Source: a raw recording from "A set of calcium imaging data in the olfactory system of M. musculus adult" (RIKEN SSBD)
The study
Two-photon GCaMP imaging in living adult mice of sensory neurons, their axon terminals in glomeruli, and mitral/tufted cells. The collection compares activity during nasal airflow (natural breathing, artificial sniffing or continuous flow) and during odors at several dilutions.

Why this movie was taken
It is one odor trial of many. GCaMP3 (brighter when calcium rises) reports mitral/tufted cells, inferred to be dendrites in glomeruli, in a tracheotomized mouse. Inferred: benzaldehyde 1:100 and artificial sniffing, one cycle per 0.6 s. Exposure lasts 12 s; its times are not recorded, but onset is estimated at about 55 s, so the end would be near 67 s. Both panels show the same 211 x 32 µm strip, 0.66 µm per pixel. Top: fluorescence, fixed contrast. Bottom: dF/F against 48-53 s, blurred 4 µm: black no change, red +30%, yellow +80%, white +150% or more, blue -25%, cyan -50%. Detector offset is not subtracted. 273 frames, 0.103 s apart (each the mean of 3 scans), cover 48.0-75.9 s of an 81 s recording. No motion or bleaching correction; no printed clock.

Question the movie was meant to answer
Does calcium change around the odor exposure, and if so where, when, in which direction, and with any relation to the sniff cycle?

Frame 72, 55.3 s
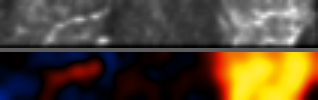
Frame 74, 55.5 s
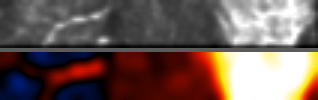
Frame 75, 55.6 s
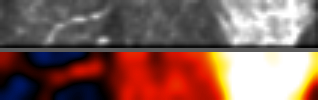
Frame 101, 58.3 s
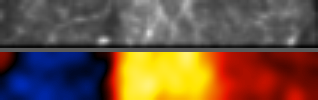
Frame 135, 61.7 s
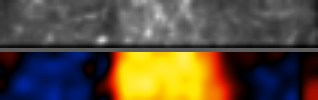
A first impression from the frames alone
Neither excited neighbor in view has the right timing to explain suppression of the airflow rhythm. Frames and notes: the suppression is evident by 55.3-55.5 s, when the middle tuft is still flat or only about 10% up. It outlasts the far tuft's excitation, which is gone by 58.9 s, by more than 5 s. After 67.5 s the middle tuft is at 70-80%, yet the finely branched tuft has its largest sniff peaks. Far activity could start the suppression but not maintain it. Middle activity could maintain it but did not start it, and it does not suppress after offset. Inference: simple lateral inhibition from one visible neighbor is insufficient. Odor acting on this glomerulus's own sensory neurons (antagonism or masking of the airflow response), unseen glomeruli, or long-lasting presynaptic inhibition fit better.

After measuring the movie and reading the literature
Odor silences one glomerulus's sniff rhythm; neighbors inconclusive
During a 12 s odor one cluster of nerve-cell branches nearly loses its sniff-by-sniff calcium rhythm, which returns after the odor, in four of four trials of one field in one animal, but these movies cannot show whether either excited neighbor causes it.

The decisive tests of cause (sensory-terminal imaging, GABA-B block, a wider field, odor-free trials) cannot be run on these files, and the one timing test that could be run on onset went against the finding.

What is seen, in 4 of 4 trials of one field: before odor the finely branched glomerulus shows a sniff-locked calcium rhythm of about 19 points. In the main trial it falls to 4 after odor arrives, climbs to about 12 during exposure, and reaches 25 after odor as the mean rises by about 36%. Relative to current fluorescence it simply returns to baseline, 18-21 points in all four trials, so the 'largest peaks' partly reflect a brighter cell. Noise, drift, saturation and averaging do not explain the loss.

The first reader argued that neither visible neighbor has the right timing. One leg fails. At 55.3 s the left was in a normal trough. The first missing peak falls 0.33-0.42 s after far onset, and the first missing rise at 0.36-0.43 s; the middle is by then at +28-47% and +21-40%. In 0 of 4 trials can suppression be shown to precede middle excitation, nor can the reverse be shown: one sniff per 0.6 s is too coarse. The other two legs hold: far excitation has largely gone by 59-61 s while suppression fades slowly, and the middle mean stays high after odor, although its sniff rhythm collapses then.

Can a neighbor's signal predict the loss? The middle rhythm predicts left amplitude in held-out trials about as well as an odor step, but within the odor period it fails in 3 of 4, so it mostly marks when odor is on. A slow process started by far excitation does better there (R2 0.67, 0.06, 0.58, 0.14), which weakens the reader's dismissal of far; alone it cannot explain the offset step (0.56 amplitude, 0.31 mean over the whole movie). An odor clock with slow adaptation fits equally well once an offset term is added. Thus 'no single neighbor alone' is supported for whole-movie time courses, but neighbor contribution is not excluded.

The literature leans to loss of excitatory drive: suppressed mitral/tufted calcium nearly always accompanies suppressed glutamate (PMC8059884). GABA-B presynaptic inhibition is weakened, since suppression survived its block (PMC8578712). Strong lateral inhibition can come from a few glomeruli up to 1 mm away (PMC6367436), outside this strip.

Conclusion: a repeatable odor-evoked suppression of a known kind, in one field. Sensory-neuron antagonism is inference. The source paper could not be opened and may plot these traces.

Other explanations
1. Far-triggered inhibition with slow (3-6 s) decay, plus an offset event (about 20%). For: best single term for left mean before offset (R2 0.59), amplitude 0.70; the only neighbor term with positive within-odor prediction in 4 of 4 held-out trials, though near zero in two (0.67, 0.06, 0.58, 0.14). Against: alone 0.56 and 0.31 over the whole movie, because it cannot make the offset step; an odor clock with decay is indistinguishable.
2. Middle glomerulus via its sniff-locked output (about 8%). For: held-out amplitude R2 0.60-0.63 in each of 4 trials, 0.65-0.78 before offset (odor step 0.65-0.70 and 0.56-0.71). Against: within the odor (57.5-66 s) it fails in 3 of 4 trials (0.14, -0.19, -0.54, -0.53), so its fit is mostly odor gating; poor for left mean (0.27); trials with weaker middle are not less suppressed (left -3.6, -4.1, -7.2, -0.9% against middle 107, 83, 66, 94%; residual r +0.55, but 0.08 after removing trial means; n=4). Middle mean fits nothing over the whole movie (-0.02), yet 0.53-0.67 before offset.
3. Unseen glomeruli, granule cells or feedback (about 17%): untestable in a 32 um strip.
4. GABA-B presynaptic inhibition alone (about 3%): suppressive mitral/tufted responses persisted under GABA-B block in PMC8578712.
5. Artefact (about 2%). The movie is an excerpt, averaged over 3 scans, lightly smoothed and gamma-coded. The averaging (0.103 s) cannot create a 0.6 s rhythm loss, since the same processing shows the rhythm before and after; it does blur onset order. The loss survives dividing by fluorescence. Far saturation was 5-9% of pixels, outside the left region; vertical drift about 1 pixel. GCaMP3 nonlinearity could exaggerate loss and rebound (established knowledge).

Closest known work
Nearest: PMC8059884 (opened): glutamate and calcium imaging of mitral/tufted glomeruli; suppressive calcium nearly always accompanied by suppressed glutamate, little evidence for lateral or feedforward inhibition; receptor-level inhibition and loss of external-tufted drive are named. Same: the general inference. Left as new: only this case, an airflow rhythm lost and slowly recovering over 12 s beside two timed neighbors, in one field.
PMC8578712 (opened): suppressive responses persist under GABA-B block and vanish with APV+NBQX; counts against the presynaptic option, and shows a circuit step is needed for suppression there.
PMC7335155 (opened): odor antagonism in sensory neurons in vivo; mixtures, not odor against airflow.
PMC6367436 (opened): strong lateral inhibition comes from few, spatially unorganized glomeruli up to 1 mm away.
PMC11908152 (opened): mitral/tufted glomeruli with suppression, modeled by interglomerular inhibition; opposite emphasis.
PMC6597857 (opened): artificial inhalation; suppression of mitral/tufted activity, also by clean air.
Inagaki et al. 2020 Cell Reports on inhibition in sensory neurons (cited in PMC7335155; not opened).

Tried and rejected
Onset by threshold crossing from a sniff template: unreliable (55.08-56.72 s); replaced by missing-peak and rising-flank tests, which agree. Amplitude overshoot after odor as a separate effect: rejected, it disappears when divided by fluorescence. Middle rhythm as a predictor: good overall, fails within odor in 3 of 4. Bleed-through: rejected by phase. Trial-to-trial correlations: too few trials and gone within trial. Ranking of models with an offset term: too close to decide.

